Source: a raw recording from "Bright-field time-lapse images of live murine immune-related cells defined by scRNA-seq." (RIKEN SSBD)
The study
Single live mouse cells were filmed in bright field (Nikon Ti2-E, 20x objective), then isolated by an automated cell picker and profiled by single-cell RNA sequencing, which gave each cell its type. One set covers three cell lines; the other covers primary peripheral blood mononuclear cells (CD4+ T, CD8+ T and B cells).

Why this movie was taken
It is one of many recordings in a collection that pairs each cell's live images with its sequencing-defined type; it was not chosen for a particular event. It shows one primary CD4+ T cell. No treatment, stimulus or control is recorded; medium, temperature and substrate are unknown. Grey level is optical contrast and depends on focus; there is no fluorescent marker. Single panel, one focal plane, 30 frames, 1 min apart, 0 to 29 min. Field 32 x 32 µm, enlarged 4x (bicubic) to 0.08 µm per pixel, so fine detail is limited; contrast is fixed and no frames were dropped or averaged. The crop appears to be re-centred on the cell in each frame (inferred), so travel across the dish cannot be read.

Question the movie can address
What do the cell's outline, size and internal bright-field texture do over 29 min, if anything?

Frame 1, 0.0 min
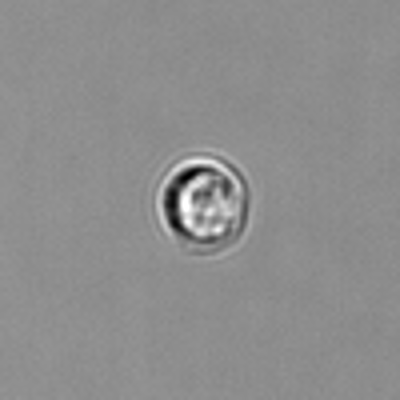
This CD4+ T cell is a small lymphocyte built largely around its nucleus, with a thin shell of cytoplasm that holds a few mitochondria and other organelles. Beneath the membrane, an actin-myosin cortex pulls against internal pressure and keeps an unpolarised cell round. In other work, chemokines or adhesive ligands break that symmetry: actin polymerises at a leading edge and myosin II gathers in a rear uropod. T-cell receptor engagement instead spreads the cell against its target, and growth into a blast takes many hours. No stimulus is recorded here, so the film asks what the cell does over half an hour by default.

At the start the cell is compact, nearly round and about 7 µm across, as expected for a resting, unactivated T cell. Its smooth, continuous border shows no blebs, lamellipodium or uropod, so the cortex is probably under fairly even tension. One side is slightly flattened, and a paler margin separates the mottled interior from the outer edge at one end; this could be off-centre cytoplasm or a low protrusion, although defocus can produce similar fringes. The mottling probably combines condensed chromatin with organelles, which cannot be told apart without a label. The intact outline gives no sign of death, but does not prove viability.

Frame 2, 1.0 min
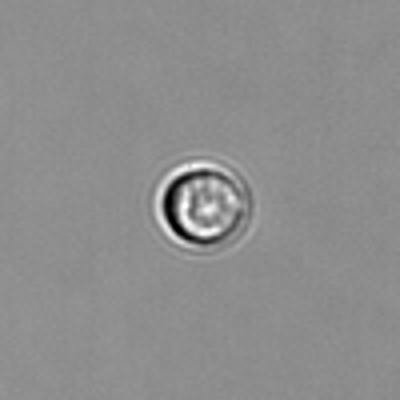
Within a minute the CD4+ T cell has rounded up. The flattened side now bulges into an almost circular outline, about 6.2 µm across its rim, and the off-centre pale margin at one end has given way to an even border. The smaller figure reflects mainly the loss of that margin, since the rounded body itself is little changed. Cortical tension could do this in tens of seconds: if the margin was a low protrusion, actin there may have disassembled while myosin II pulled the membrane back over the cell body. That favours a shallow, short-lived shape fluctuation over a stable front, since no leading edge or uropod is seen.

The interior pattern has also rearranged, from scattered patches to a ring of mottling around a bright centre. Chromatin is unlikely to reorganise that far in a minute; a loosely attached cell rolling, or a small focus shift, would present a different optical section and could also account for part of the rounding. One narrow break in the dark rim is too small to interpret. Size gives no sign of swelling or spreading.

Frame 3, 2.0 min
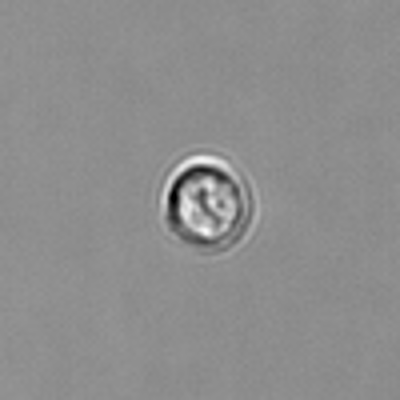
The CD4+ T cell stays compact, but its round shape is not fixed: the near-circle of a minute ago is now slightly longer on one axis and narrower on the other, by about half a micrometre, close to what this image can resolve. On one flank the sharp border has become a broader, softer shoulder. This could be a low cytoplasmic bulge where cortical tension is locally weaker, or simply a part of the surface lying out of focus. It has no flat, spreading sheet to mark it as a lamellipodium.

The interior has changed again, with the ring of mottling giving way to a curved dark band and a separate small spot. The band might be a nuclear indentation or the boundary between nucleus and organelle-rich cytoplasm. Two different patterns in two minutes suggest that the cell or its nucleus is turning, although focus drift remains possible. The single narrow gap in the rim has not persisted, so it was not a lasting opening in the cell.

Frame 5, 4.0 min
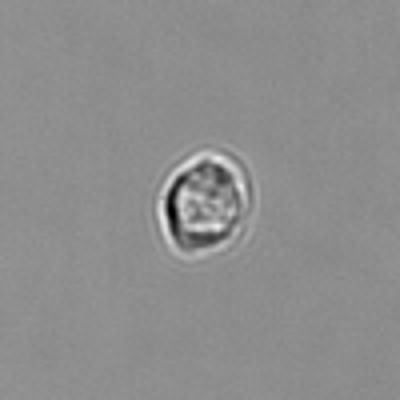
The CD4+ T cell breaks its round symmetry: still nearly circular at 3 min, it becomes an angular, elongated body within the next minute. It is now roughly 7 µm long and 6 µm wide, about a micrometre longer than before, with a blunt peak at one end and a skewed, cornered cap at the other. The cap is smooth and set off from the mottled interior by a straight pale boundary, so it is probably cytoplasm pushed out beside the nucleus.

Local actin polymerisation, or cytoplasm squeezed by myosin contraction toward a weaker patch of cortex, could do this in under a minute. Neither end can yet be called a front or a uropod. The brighter fringe around the whole cell suggests a focus change too, but defocus alone would not make corners; a roll could bring an existing bulge into profile. The cap makes a real protrusion at 0 min more plausible, so shape fluctuations may recur.

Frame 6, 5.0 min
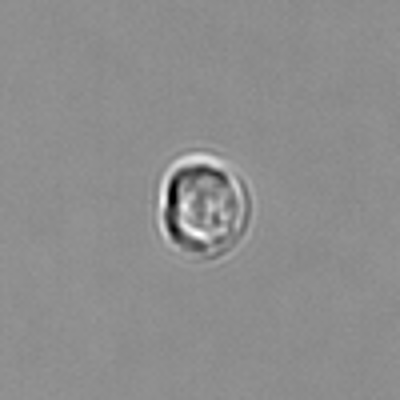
The CD4+ T cell pulls back toward a smooth oval within a minute: the blunt peak is gone and the corners of the cap have rounded off, though the body remains slightly elongated, about 7 by 6 µm. Tension in the actin-myosin cortex probably draws the peak in as local actin disassembles, so the angular shape was a brief fluctuation and not the start of stable polarity.

The cytoplasmic pocket outlasts the corners. Its pale inner boundary is now tilted and curved, and the pocket has become a crescent along one side of the mottled interior, which fits cytoplasm redistributing around an off-centre nucleus. A small turn of the cell or nucleus could tilt the boundary in the same way. A shallow dent on the adjoining flank may mark where two bulges meet, but it is near the resolution limit. The opposite edge looks soft and doubled, probably from defocus, so it cannot be read as spreading.

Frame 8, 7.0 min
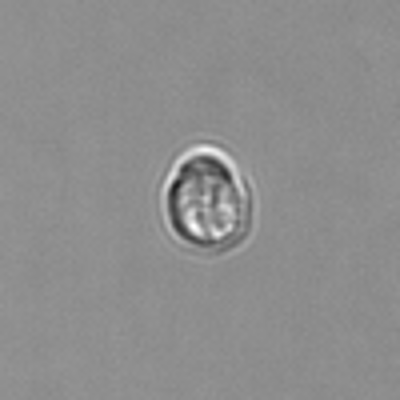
The CD4+ T cell breaks symmetry again, now pushing out a broad dome at the end opposite the earlier cytoplasmic crescent. At 6 min that crescent has largely gone and the cell is squat with one blunt corner; a minute later the corner is absorbed and the dome, about 4 to 5 µm wide at its base, lengthens the body by about half a micrometre. Cytoplasm squeezed out of one side by cortical contraction may have been pushed to the other, or actin may be polymerising under the dome.

Shallow shoulders on both sides mark its base, perhaps where cortical tension is higher. The dome is wide and its texture grades into the interior, so a small, clear bleb is less likely, but the label-free image cannot settle this. A roll could also present it in profile.

The soft, doubled edge I put down to defocus now ends in an abrupt step beside the dome, so part of it may be a real thin ledge of cytoplasm.

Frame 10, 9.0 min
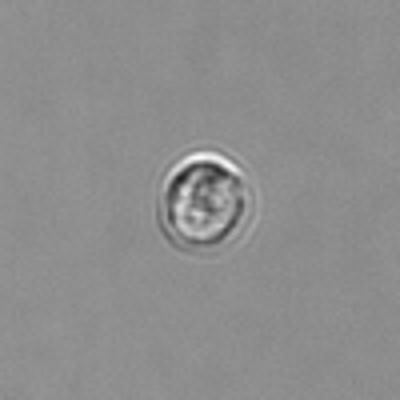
The CD4+ T cell absorbs its dome within two minutes, so this bulge too was temporary. By 8 min the shoulders at its base have smoothed into a continuous egg shape, and by 9 min the main body is nearly round, about 6 to 6.5 µm across. An actin cortex rebuilding under the bulge, with myosin II pulling it in, would fit this sequence: the notches fill first, then the body shortens. A roll that turns the dome toward the viewer could look similar. The smaller profile need not mean lost volume, because the cell may have become taller.

The faint outer margin does not stay put. It lies along the flank beside the dome at 7 min, extends around the base at 8 min, and is clearest on the opposite lower flank at 9 min. A thin ledge could shift around the cell this way, but so could defocus on a turning cell, which weakens my case for a real ledge. The reshuffled interior also favours turning. No lasting front or uropod has formed.

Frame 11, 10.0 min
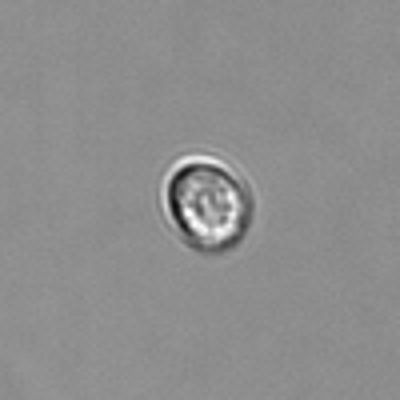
The CD4+ T cell leaves its near-round state within a minute and becomes a smooth oval, about 7 to 7.5 µm long and still about 6 µm wide. The whole body lengthens along an oblique axis, with no dome, corner or notched base, so this differs from the local bulges at 4 and 7 min. Uneven cortical tension, with actin and myosin squeezing harder around the waist, could do it. A roll that lays a taller axis on its side would look much the same, and needs no change in volume.

The thin outer margin beside the lower flank at 9 min is gone, while the opposite flank and adjoining end now have a broad, soft border. A ledge could have been withdrawn on one side and formed on the other, but this quick swap better fits a tilting cell or a focus shift. The interior agrees: a bright crescent now lines one end around a dark, hooked patch, too large a change for chromatin remodelling.

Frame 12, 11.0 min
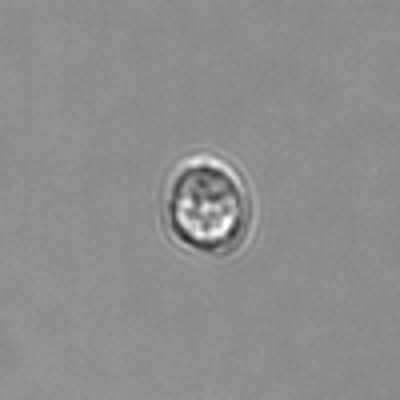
The CD4+ T cell keeps its oval form but swings its long axis by roughly 30 to 40 degrees within a minute, and its profile shrinks slightly, to about 6.8 by 5.7 µm. One end now comes to a low, blunt peak, with no neck or flat sheet to mark it as a front. Cortical tension shifting around the cell could redirect the axis, but a turn of the whole cell would do the same, and a partial tilt upright would also shorten the profile without loss of volume.

The interior keeps part of its layout this time: the bright crescent still lines the same end, while the dark patches now sit nearer the opposite, peaked end. That fits a modest turn with the nucleus or organelles off-centre.

The soft flank has split into a sharp inner rim and a faint outer band. A thin cytoplasmic ledge could give this, but stronger fringes around the whole cell point to a focus change, so I would not call it spreading.

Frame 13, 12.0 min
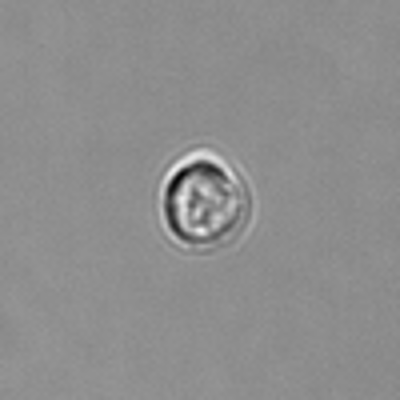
The CD4+ T cell fills out sideways while keeping the peak at the same end. The main body is still about 6.6 µm long but has widened slightly to about 6 µm, and the low peak is now a more pointed corner with straighter shoulders. Actin pushing locally, or cortical tension drawing the shoulders in, could sharpen it. With no neck or extending sheet, it is not yet a front, though this corner has at least lasted a second minute.

One flank has lost its strong dark rim, which is now faint and broken, while a thin outer line persists roughly half a micrometre or more beyond it. Because that outer band stays on the same flank as at 11 min, a low cytoplasmic ledge becomes somewhat more plausible, but the thick rim on the opposite side suggests the cell has also tilted through the focal plane. The bright crescent has moved from the end opposite the peak to that thick-rimmed flank, again favouring a turn of the cell or its contents over chromatin remodelling.

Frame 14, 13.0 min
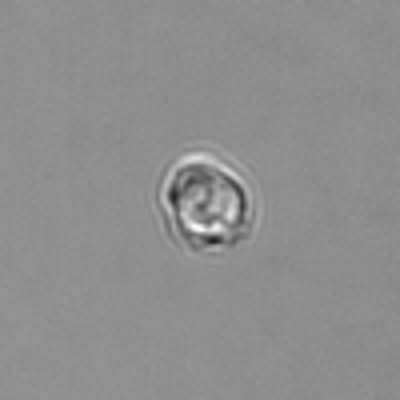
The CD4+ T cell loses its peak and becomes irregular at the opposite end within a minute. The peak, which had lasted two minutes, relaxes into a broad, rounded cap, so it was no more a stable front than the earlier bulges. The far end is now a flattened base about 4 to 5 µm wide, with a small, ragged corner on each side. These corners break the outline itself, so defocus alone is a poor explanation; they are probably short actin-supported folds or ruffles, or cytoplasm gathered beside a locally tightened cortex. A turn that brings an existing rough face into profile is also possible.

The flank that had faded regains a firm rim, while a doubled border with a shallow indentation appears on the opposite flank. That swap weakens my 12 min case for a ledge fixed to one side. The bright crescent now lines the base and the dark interior forms a hook, again favouring a turn. The main body remains about 7 by 6 µm, with no sign of swelling or sustained spreading.

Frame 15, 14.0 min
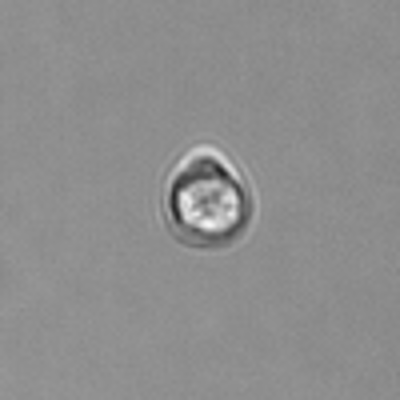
The CD4+ T cell becomes a smooth teardrop within a minute, about 7 µm long and 6.5 µm wide. The broad cap narrows into a blunt cone while the ragged corners at the opposite base disappear. The interior keeps much of its pattern through this change, turned by only about 30 degrees in the image plane, so a large roll is unlikely to have hidden the corners; they were more probably brief folds or pockets that the cell drew back in. The cone fits cytoplasm pushed or squeezed past the nucleus by local actin growth or cortical contraction. It rises over dark material already gathered on that side at 13 min, which hints at a recurring weak or active site.

The interior now separates more clearly than before: a bright, rounded, mottled body about 5 by 4.5 µm, probably the nucleus with clumped chromatin, sits toward the base, and a darker cap, probably cytoplasm and organelles, fills the cone. A focus change could heighten this contrast, but would not by itself taper the outline. The band around the base may be thin cytoplasm or a fringe. Neither a front nor a uropod can be assigned yet.

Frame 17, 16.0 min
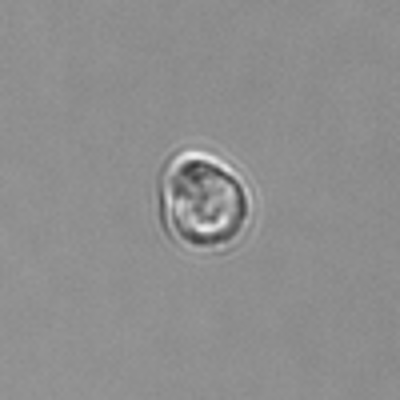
The CD4+ T cell withdraws its cone and then bulges again near the same end, in about a minute each way. At 15 min it is a nearly perfect circle, about 6.3 µm across, with an even rim. By 16 min it is a lopsided oval, about 7 by 6 µm, with a blunt, broader peak shifted some 30 degrees around the edge and a straightened shoulder on one side. Cortical contraction drawing the cone in, then cytoplasm pushing out where the cortex is still weak or actin regrows, would fit.

The mottled interior keeps a bright arc at the base throughout, and dark, probably cytoplasmic or organelle-rich material refills the peak. This partly preserved layout supports the recurring site suggested at 14 min over a large roll, although uneven illumination could help hold the arc there. A narrow outer band beside the peak may be a thin ledge or a defocus fringe. Full rounding in between means that polarity, if present, is not yet stable.

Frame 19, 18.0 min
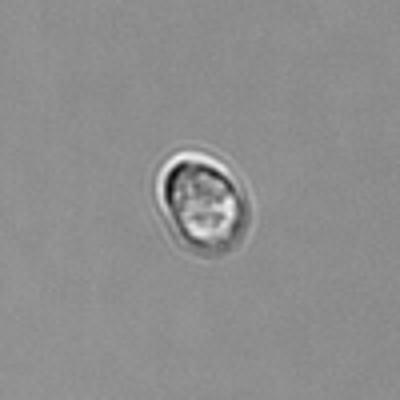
The CD4+ T cell carries its bulge on rather than withdrawing it, then takes the elongation into the whole body. By 17 min the straightened shoulder has deepened into a shallow hollow, setting off a blunt peak about 2.5 µm wide. A minute later that flank is convex, the opposite flank is flattened, and the cell is an oblique oval of roughly 7.3 by 5.5 µm. Cortical contraction that pinches one flank and then the other, with cytoplasm pushed toward the ends, would fit; so would a turn that hides one hollow and presents another.

The same end has now protruded for about three minutes, the longest run so far, but it has broadened, not advanced as a front. A soft band at the opposite end widens to about 0.7 µm, perhaps thin cytoplasm there, though a tilt out of focus is as likely.

The bright arc at the base breaks into mottling at 17 min and returns only in altered form, so it was weaker evidence against a roll than I suggested at 16 min.

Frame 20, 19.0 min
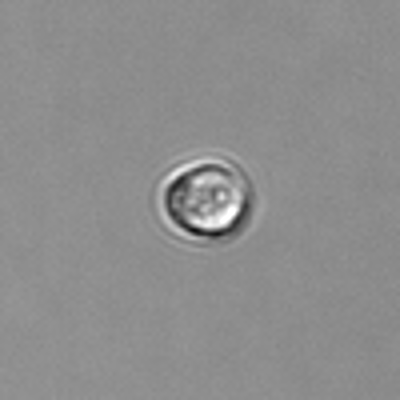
The CD4+ T cell gives up most of its whole-body elongation within a minute and contracts into a blunt egg, about 6.6 by 5.9 µm. Its one tapered end lies roughly 45 degrees around the edge from the end that led at 18 min. The flattened flank has rounded out, so cortical tension is probably more even again, with cytoplasm drawn back from the ends; a cell tipping partly upright would also shorten the profile at constant volume.

The interior returns to the layout of 14 min: a bright, rounded, mottled body about 4.5 µm across, probably the nucleus, sits off-centre, with a darker pocket of likely cytoplasm and organelles filling the taper. Recovering this arrangement at a different angle favours a persistently eccentric nucleus in a turning cell, and weakens the case for a protrusion site fixed on one side. The soft band at the far end has shrunk, and a nearby stretch of rim is faint and doubled, as tilt or defocus would produce, so spreading is not supported.

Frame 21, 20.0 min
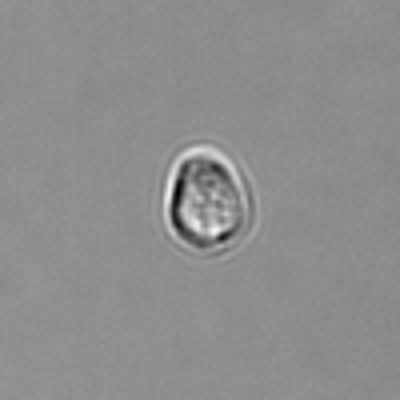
The CD4+ T cell stretches again within a minute, from a blunt egg into a longer one about 7.3 by 5.8 µm, with its tapered end roughly 80 to 90 degrees around from the last. The darker pocket, probably cytoplasm and organelles, again fills the taper, while the brighter, mottled, probably nuclear region lies toward the broad base. An eccentric nucleus in a cell that had swung round as a unit would keep this pairing, but the fine mottling does not line up after such a turn, so a simple swing in the image plane is not supported. The cell may have tipped as well as turned, or withdrawn one bulge and squeezed cytoplasm out at a new site, carrying organelles with it.

The length is back near its 18 min value, so some of the 19 min shortening may have been tipping and not contraction. Uneven cortical tension remains plausible, since the base now has two straightened faces meeting at a blunt corner. The stronger fringe around the taper suggests a height or focus change, so it is not evidence for a lamellipodium; neither end narrows into a uropod.

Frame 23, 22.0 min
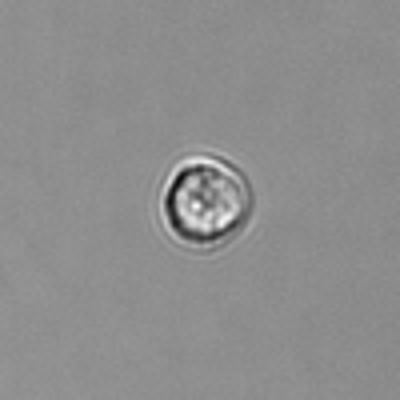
The CD4+ T cell loses its taper within a minute, shortening from about 7.3 by 5.8 µm to a blunt, nearly round body of roughly 6.4 by 5.8 µm at 21 min. It then fills out sideways to about 6.3 µm each way at 22 min. Cortical contraction could draw the taper in and push cytoplasm toward the flank, as in earlier withdrawals.

The interior offers another reading: the darker material, probably cytoplasm and organelles, no longer sits in a pocket at one end but appears as an irregular patch near the centre, ringed by brighter mottling. Tipping the cell upright would place that pocket above or below the nucleus and shrink the profile without volume loss. The patch persists at 22 min, though its shape changes.

The flank that widens has a faint, doubled rim about half a micrometre deep; a thin ledge or tilt could give this, so spreading is unproven. The two straightened basal faces have also softened, so they were temporary.

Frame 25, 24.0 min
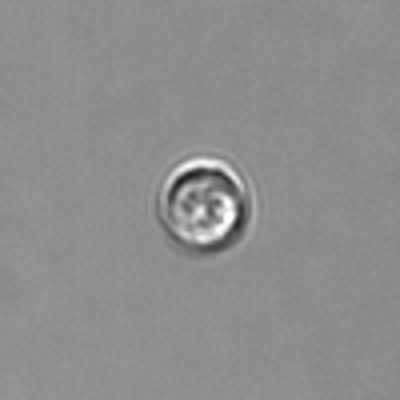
The CD4+ T cell holds its size through these two minutes while the flank with the faint, doubled rim first loses its firm edge and then recovers it. At 23 min that flank looks like a shallow bulge set off by a sharp step, with mottled texture reaching across the band. Its outer border, however, stays within about 0.1 µm of where it lay at 22 min, and the cell is no wider across it, so cytoplasm has not visibly been pushed out. The flank has more probably tipped through the focal plane, which would replace its dark rim with a pale band; a thin ledge already present at 22 min cannot be excluded. By 24 min the step is gone and a firm rim is back, which fits a tilt undone as well as a ledge withdrawn.

The interior favours some turning: a bright body about 4.5 to 5 µm across with dark clumps, probably the nucleus, again sits off-centre beneath a darker crescent of likely cytoplasm and organelles. This layout now appears without a taper, so an eccentric nucleus need not accompany a protrusion. The soft band has reappeared on the opposite, lower flank, where tilt remains as likely as a ledge.

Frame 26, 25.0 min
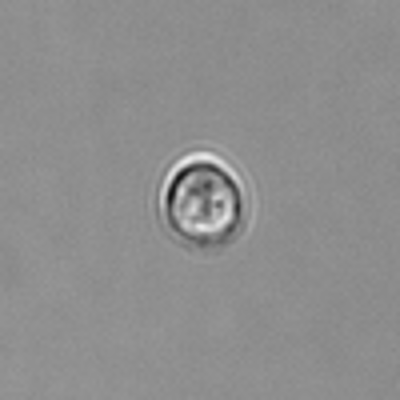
The CD4+ T cell tightens into a blunt egg within a minute, narrowing from about 6.3 to 5.9 µm across while the end that carried the dark crescent becomes a low taper with one straightened shoulder. Cortical contraction along the flanks could squeeze cytoplasm toward that end, but the taper is shallow and has no neck or sheet, so it looks like another brief fluctuation.

The crescent itself thins to little more than an ordinary rim, and the bright, mottled interior now nearly fills the outline, with its dark clumps rearranged. If the crescent had been a pocket of cytoplasm, a taper alone should not have emptied it; the cell has more likely turned so that its nucleus appears centred, or a focus change has thinned the dark band. My 24 min reading of that crescent as cytoplasm is therefore less secure.

The opposite end keeps a soft margin, now with a broken, smudged rim. Small membrane folds are possible there, but tilt out of focus is as likely, so spreading remains unsupported.

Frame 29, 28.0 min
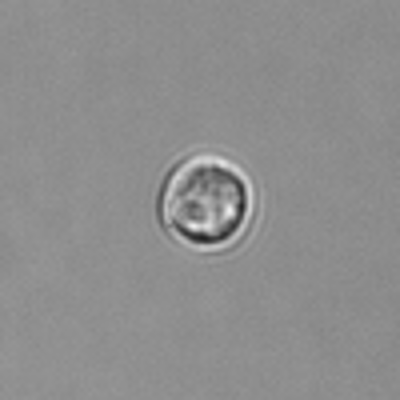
The CD4+ T cell goes through one more stretch and recoil. By 26 min its low taper has become a skewed corner and the body measures about 7 by 5.6 µm; a minute later the corner is gone and the main body is rounder. Cortical squeezing followed by relaxation would fit, as would partial tipping.

At 27 min a soft crescent lies along the lower flank opposite the thickest rim. By 28 min that flank is firm, and a pale band nearly 1 µm deep, ending in an abrupt step, has replaced the thick rim on the other side. The band runs on from the bright fringe around the top of the cell, and the cell as a whole widens across it by no more than about 0.4 µm. Most of the band is therefore probably the same edge lying at a different height, with firm and soft sides exchanged as the cell tips. A thin cytoplasmic bulge could add to it, but neither a bulge nor spreading is established. The rearranged interior, with a new dark patch near the step, also favours some turning or tipping.

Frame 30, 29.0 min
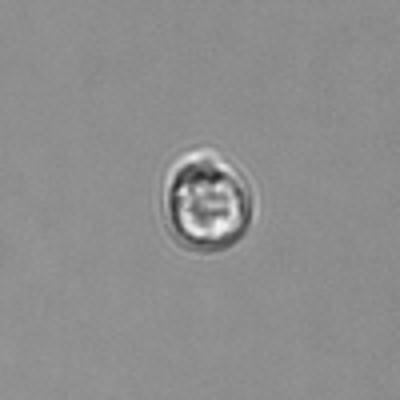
The CD4+ T cell ends the film by pushing out a small nub, about 1.5 to 2 µm wide and up to 1 µm high, with a sharp notch on one side. This is narrower than the 17 min peak. Pressure may have driven cytoplasm through a locally weak cortex, as in a bleb, or actin may have pushed the membrane out; the film stops before showing whether it retracts.

The 28 min pale band and its step have gone, as expected if that flank had mainly tipped through focus. The cell is now about 7 to 7.5 by 6.4 µm, and the 14 min layout returns: a bright, mottled body, probably the nucleus, lies opposite a darker, likely cytoplasmic cap beneath the nub. The soft margin at the other end may still be tilt.

Over 29 min, the cell repeatedly changes shape without sustained growth, stable polarity or clear spreading. It may also turn, but its fine mottling is mostly lost from one minute to the next, so turning can be suspected and not followed. Such continual reshaping suggests a living, active cortex, although passive turning could contribute; activation cannot be judged from it.

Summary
A resting T cell is mostly nucleus inside a thin shell of cytoplasm, held round by an actin-myosin cortex pulling against internal pressure. Where that balance shifts locally, cytoplasm can bulge out and be drawn back.

This CD4+ T cell began compact, about 6.5 to 7 µm across. It became angular at 4 min and an oval at 5 min, raised a broad dome at 7 min and was nearly round by 9 min. It formed ragged basal corners at 13 min, a cone at 14 min, and a circle at 15 min. The longest protrusion ran from 16 to 18 min. Further tapers and recoils followed at 20 to 28 min, and a narrow nub stood out at 29 min.

Most bulges lasted one to three minutes. None became a stable front or uropod. Local cortical contraction and actin growth probably drove much of the reshaping, while turning or tilting may have contributed to changes in profile and interior.

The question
The movie answers this partly. The outline clearly changes: compare the compact cell at 0 min, dome at 7 min, ragged base at 13 min, egg at 20 min and nub at 29 min. A B cell filmed on the same plate elongates just as strongly, so such reshaping is not special to this cell or a sign of activation.

Size shows no growth. The body fluctuates between roughly 5.5 and 7.5 µm along its axes and ends near its starting diameter. The whole profile, fringes included, averages about 8% smaller in area after 8 min, a change that focus alone could make; one focal plane gives no height, so volume is unknown.

The mottled texture also rearranges, usually within a minute: most successive interiors resemble each other little more than interiors many minutes apart, even allowing for a turn in the image plane. The clearest exception is 13 to 14 min, when the pattern persists with a turn of about 30 degrees. A bright body with a darker pocket recurs loosely at 14, 19, 20 and 29 min. Nuclear or organelle movement, whole-cell turning and focus changes cannot be separated. The cause of the reshaping, and whether the cell is activated, remain unanswered.

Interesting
First, the darker pocket often lies beneath the protruding end (14, 19, 20, 29 min). It may be organelle-rich cytoplasm beside an eccentric nucleus, hinting at latent polarity. Confidence is low, since a similar crescent appeared without a taper at 24 min and the interior tends to be darker on one fixed side of the image throughout. Labels for nucleus, mitochondria and centrosome, imaged in 3D, would test this.

Second, most of the clear protrusions (7, 12, 14, 16 to 18, 20, 29 min) face roughly the same side of the dish. The bright edge fringe lies on that side in nearly every frame, and also in the B cell from the same plate, but not consistently in CD4+ T cells from two other plates. Uneven optics may therefore sharpen that side and blur protrusions on the other; a recurring weak cortical site, flow or an adhesive contact remains possible. Confidence in a biological bias is low. Uncropped positions, neighbouring cells and a rotated dish would help.

Third, the notched nub at 29 min may be a bleb or a small actin-driven protrusion. In other cells, bleb retraction takes 1 to 2 min (PMC4632591), so one-minute frames could catch a bleb but not its mechanism. The stepped flanks at 23 and 28 min look similar but add little or no width, so they are more probably tilted edges. Membrane and F-actin reporters at second-scale intervals, with myosin II or Arp2/3 inhibition, would distinguish these.

